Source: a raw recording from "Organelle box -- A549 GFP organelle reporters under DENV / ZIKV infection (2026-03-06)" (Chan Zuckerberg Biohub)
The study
Live A549 human lung adenocarcinoma cells, each well carrying one GFP-tagged organelle marker, were imaged in 3D every 6 hours on a spinning-disk confocal. Wells were infected with dengue virus or Zika virus, or left uninfected (two wells).

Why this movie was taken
It is one of 9 fields from dengue well C3 with this marker; there are also 9 Zika fields (D3) and 17 uninfected fields (A3, B3). It was not chosen for what it shows and may be uneventful. Left: GFP-tagged VPS35, a marker for retromer/endosomes, as the archive's maximum projection, which may not span the cells' whole depth; gamma 0.7, fixed contrast, brightest parts can saturate. Right: label-free phase reconstructed from brightfield, one plane. Four frames, at 0, 6, 12 and 18 h after the first; filming began a few hours after virus was added, dose not given. 0.353 µm per pixel. No channel reports which cells are infected. Cells can move, divide or detach unseen between frames. Bleaching, drift and focus are uncorrected. Fields of one well may overlap and are not independent replicates.

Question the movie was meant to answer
Do the VPS35-GFP signal and the cells' appearance change over 18 h in a dengue-infected well, and if so, how does this compare with Zika-infected and uninfected wells?

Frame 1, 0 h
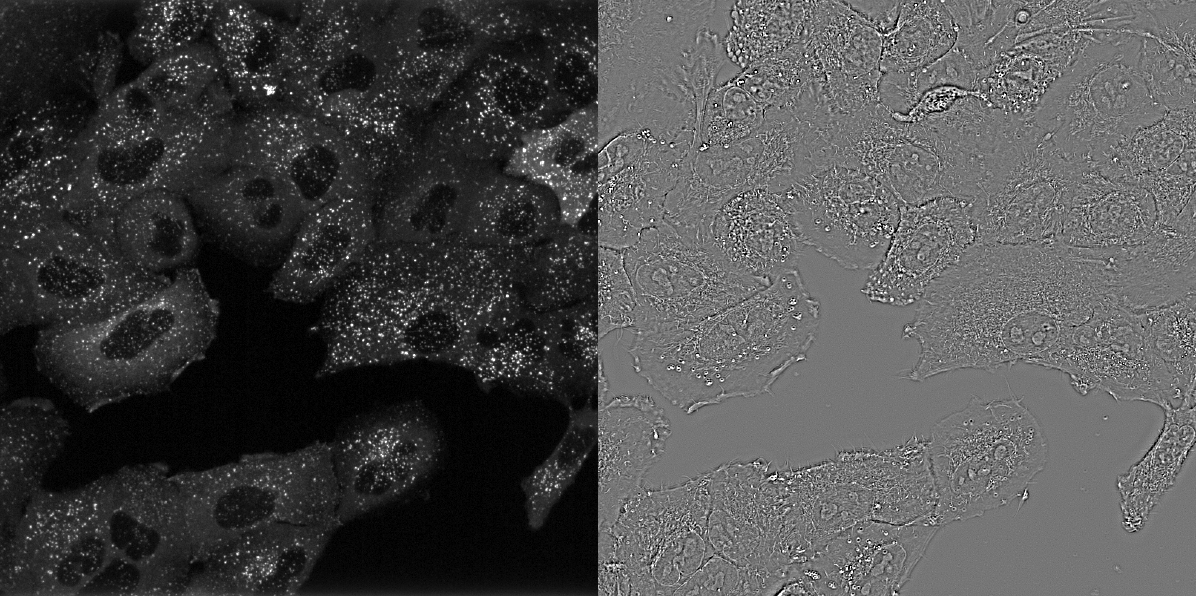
VPS35 is the core of retromer, a cytosolic coat complex that Rab7 and sorting nexins recruit to endosomes, where it pulls receptors and other cargo out of the degradative path and returns them to the Golgi or plasma membrane. The tagged protein therefore reports two exchanging pools, one on endosomes and one free in the cytosol. Dengue is known to enter by endocytosis, fuse from acidifying endosomes and then replicate on ER membranes. The experiment asks whether endosomal sorting changes as infection proceeds; a few hours after virus addition, much of the first entry is probably over.

At this point the A549 cells keep an ordinary endosomal network: VPS35 sits on many separate puncta spread through the cytoplasm, over a fainter cytosolic haze that nuclei exclude. Puncta over nuclei are probably endosomes above or below them, merged by projection. Cells differ widely: some carry dense puncta, while others show few puncta or stronger haze, probably from unequal expression, cell thickness or recruitment. One compact bright cluster stands out.

Most cells are flat, with visible nucleoli, and thin margins border the open gap. One narrow, high-contrast cell looks contracted, but there is no general cytopathic effect. Nothing identifies infected cells, so this is the baseline.

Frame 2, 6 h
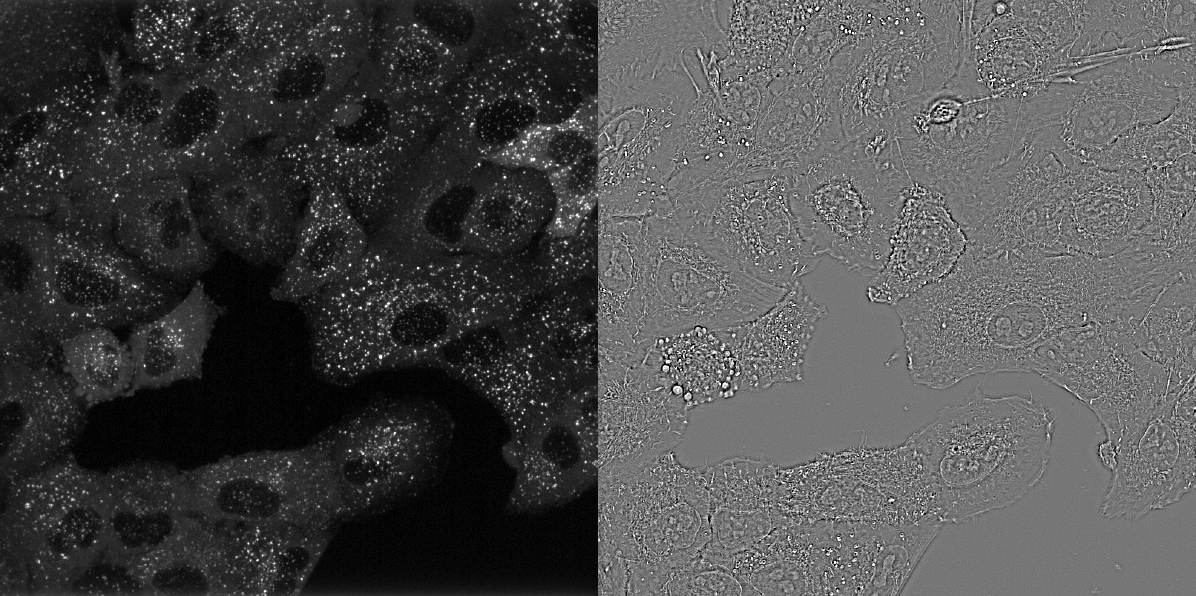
Most of the A549 cells keep their retromer network: VPS35 still marks dispersed endosomes over a cytosolic pool, with no field-wide clumping or loss to haze. The clearest change is at the gap edge, where two smaller cells now occupy the place of one large, haze-rich cell. Their similar strong cytosolic VPS35 suggests they are its daughters, though mitosis fell between frames. In both, the brighter puncta gather near the nucleus, as endosomes commonly do around the microtubule-organizing centre.

One of the pair is spread, but the other is compact, with surface blebs and refractile vesicle-like bodies. It could be a daughter slow to respread, or a cell under stress or starting to die; dengue could contribute, but nothing here shows it is infected. A clearer candidate for dying is the contracted cell within the sheet, which has shrunk to a small refractile body on a thin tether, lying over a neighbour's nucleus.

Cells bordering the gap remain motile and the opening is about a fifth smaller: the narrow cell at its far side has apparently flattened, and the opposite front keeps a broad lamella. The earlier bright cluster is gone, perhaps dispersed or carried away with its cell.

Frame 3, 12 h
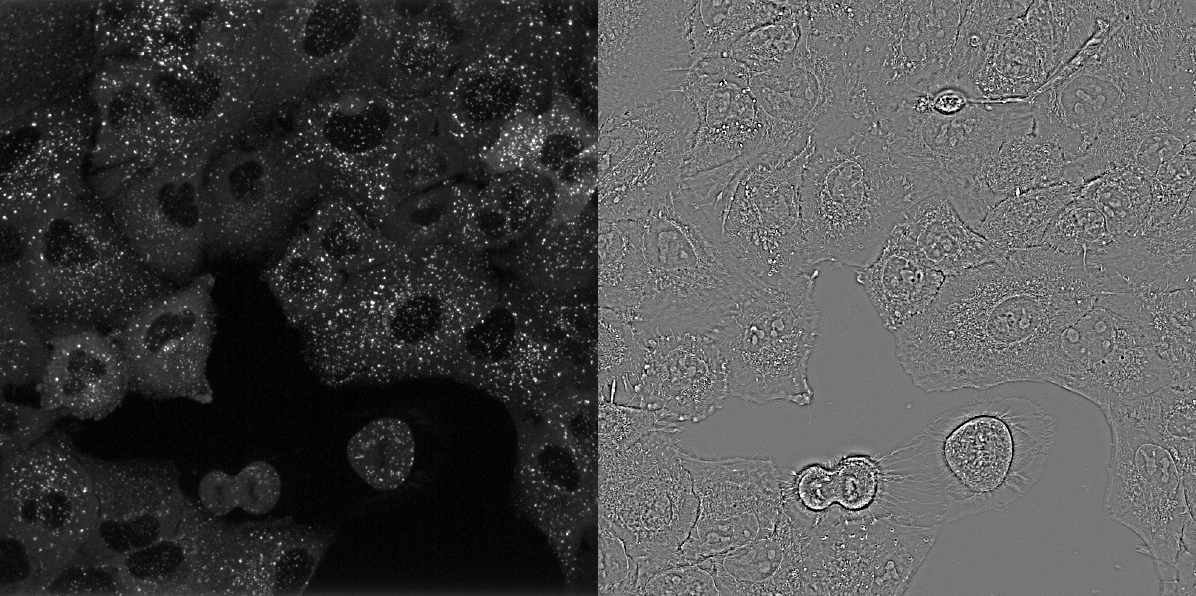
Cell division now dominates the change at the gap edge. The broad-lamella cell has rounded up, leaving retraction fibres and a thin adherent footprint. A straight central band that excludes VPS35 is probably its metaphase plate seen edge-on. Its endosomes stay as separate puncta around the chromosomes, so at this stage of mitosis VPS35 is still on membranes, and each daughter could inherit a share. Next to it, a constricted pair is in cytokinesis, each half holding its own dark chromosome band. It shows more haze and fainter puncta, much like the haze-rich cell there at 6 h, so this need not be VPS35 release.

Across the gap, two smaller cells replace the compact cell at the edge, probably its daughters. The blebbed cell has largely flattened, with only small blebs left at its margin and endosomes around its nucleus, which favours slow respreading or recovery over the early death considered at 6 h. The small refractile body in the sheet has not respread.

Interphase cells keep dispersed retromer puncta. The culture is still proliferating without general cytopathic effect, but which cells are infected remains unknown.

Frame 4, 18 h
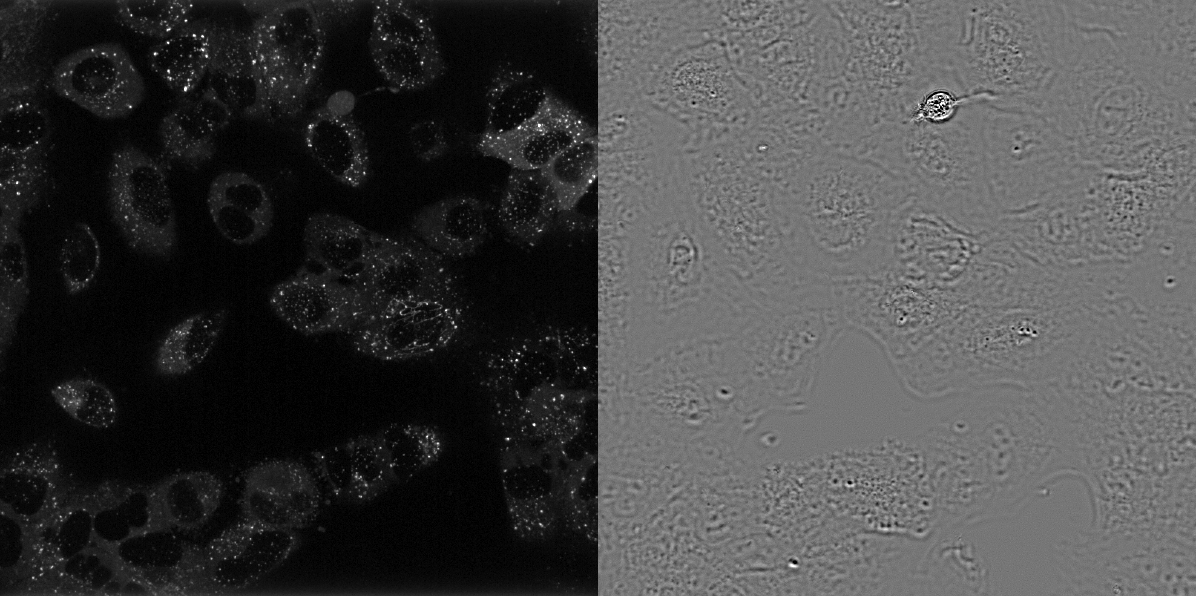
The A549 sheet stays attached and is closing its gap, so the apparent shrinkage of VPS35 into isolated ovals is not evidence of retraction or endosome loss. Phase still shows spread cells where VPS35 now looks absent. Focus has moved, probably upward, so the projection catches mainly the taller perinuclear regions and misses thin lamellae. Two other fields of this well stay sharp at 18 h and keep puncta across their cytoplasm, so the ovals are not a well-wide response. Puncta number and haze cannot be compared with 12 h here.

Neither mitotic figure remains, and spread cells, probably including the respread daughters, now bridge the gap into two openings totalling less than half its 12 h area. The upper front has also advanced.

In one large cell bordering the gap, VPS35 forms thin lines over the nucleus, where only puncta showed at 12 h: retromer tubules, aligned endosomes or surface folds newly brought into focus.

The contracted cell, a refractile body since 6 h, is about 10 µm across and still sharp, as expected if it sits high. Its VPS35 is smooth, without resolved puncta; it is probably dying, from unknown cause. One oval cell shows two nuclear voids, much as the cell there did at 0 h, so its binucleation or lobed nucleus is not new.

This field shows no general cytopathic effect by 18 h, but any dengue effect on retromer remains unresolved without infection labelling.

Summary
VPS35, retromer's core subunit, cycles between the cytosol and endosomes, where it helps send cargo to the Golgi or plasma membrane rather than to lysosomes. From 0 to 12 h these A549 cells kept that system running: VPS35 marked scattered puncta over a cytosolic haze, in nearly constant number, with no general clumping or loss from membranes. They also kept dividing. By 6 h two haze-rich cells, probably daughters, replaced one large edge cell; one was blebbed but had largely flattened by 12 h. At 12 h one cell was probably in metaphase, with VPS35 still on puncta, while a neighbouring pair was in cytokinesis. At 18 h the sheet bridged its gap, and spread cells lay where the mitotic cells had been. Attached cells then showed VPS35 mainly near their nuclei, but because focus had moved and the projection missed thin margins. The contracted cell of 0 h became a small refractile body by 6 h, stayed so to 18 h and is probably dying; there was no general cytopathic effect.

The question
The movie answers it only partly. At 0, 6 and 12 h VPS35 distribution showed no consistent shift across the field: automated spot counts stayed within about 4%, and differences between cells exceeded any visible trend. The cells' appearance changed mainly through spreading, migration and division. At 18 h VPS35 became dimmer and perinuclear, but phase showed spread cells in the dark areas and had lost fine detail, so this cannot count as a dengue effect. Two other dengue fields, one Zika field and two uninfected fields stayed in focus to 18 h. All kept dispersed puncta over haze, and their spot counts rose (about 9% and 15%, 24%, 23% and 38%) as most of them filled in with cells; none showed the isolated ovals. So no gross VPS35 change separates the conditions in this small sample, from one dengue, one Zika and two uninfected wells. Some infected cells could differ subtly without being recognised; per-cell counts and infection labelling are needed.

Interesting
1. The probable metaphase cell at 12 h kept VPS35 on discrete puncta. Rounded, probably mitotic cells in Zika and uninfected wells also carry puncta over haze, so this is not particular to the dengue well. Retromer may stay membrane-bound in mitosis, letting daughters inherit ready endosomes. I am fairly sure of the puncta, but these are single moments in a few cells. Imaging every few minutes with Rab7 and DNA markers, plus photobleaching, would test whether VPS35 exchange slows.

2. At 18 h one large cell bordering the gap shows VPS35 in linear streaks over its nucleus, where earlier frames show only puncta. Retromer with sorting nexins does coat tubular carriers [PMC7990337], but aligned endosomes or folds in the cell's upper surface would also fit; confidence is low because focus had moved. Fast z-stacks with sorting nexin, microtubule and membrane markers would separate them.

3. High cytosolic VPS35 seems to persist in particular cells: the bright cell or pair at the field's edge through 18 h, the haze-rich cell's probable daughters at 6 and 12 h, and the cytokinetic pair, whose haze and faint puncta resemble those of the cell there before. Inherited transgene expression exceeding membrane binding sites is likely, though not proven. Lineage tracking with total-GFP and endogenous-VPS35 measurements would test it.

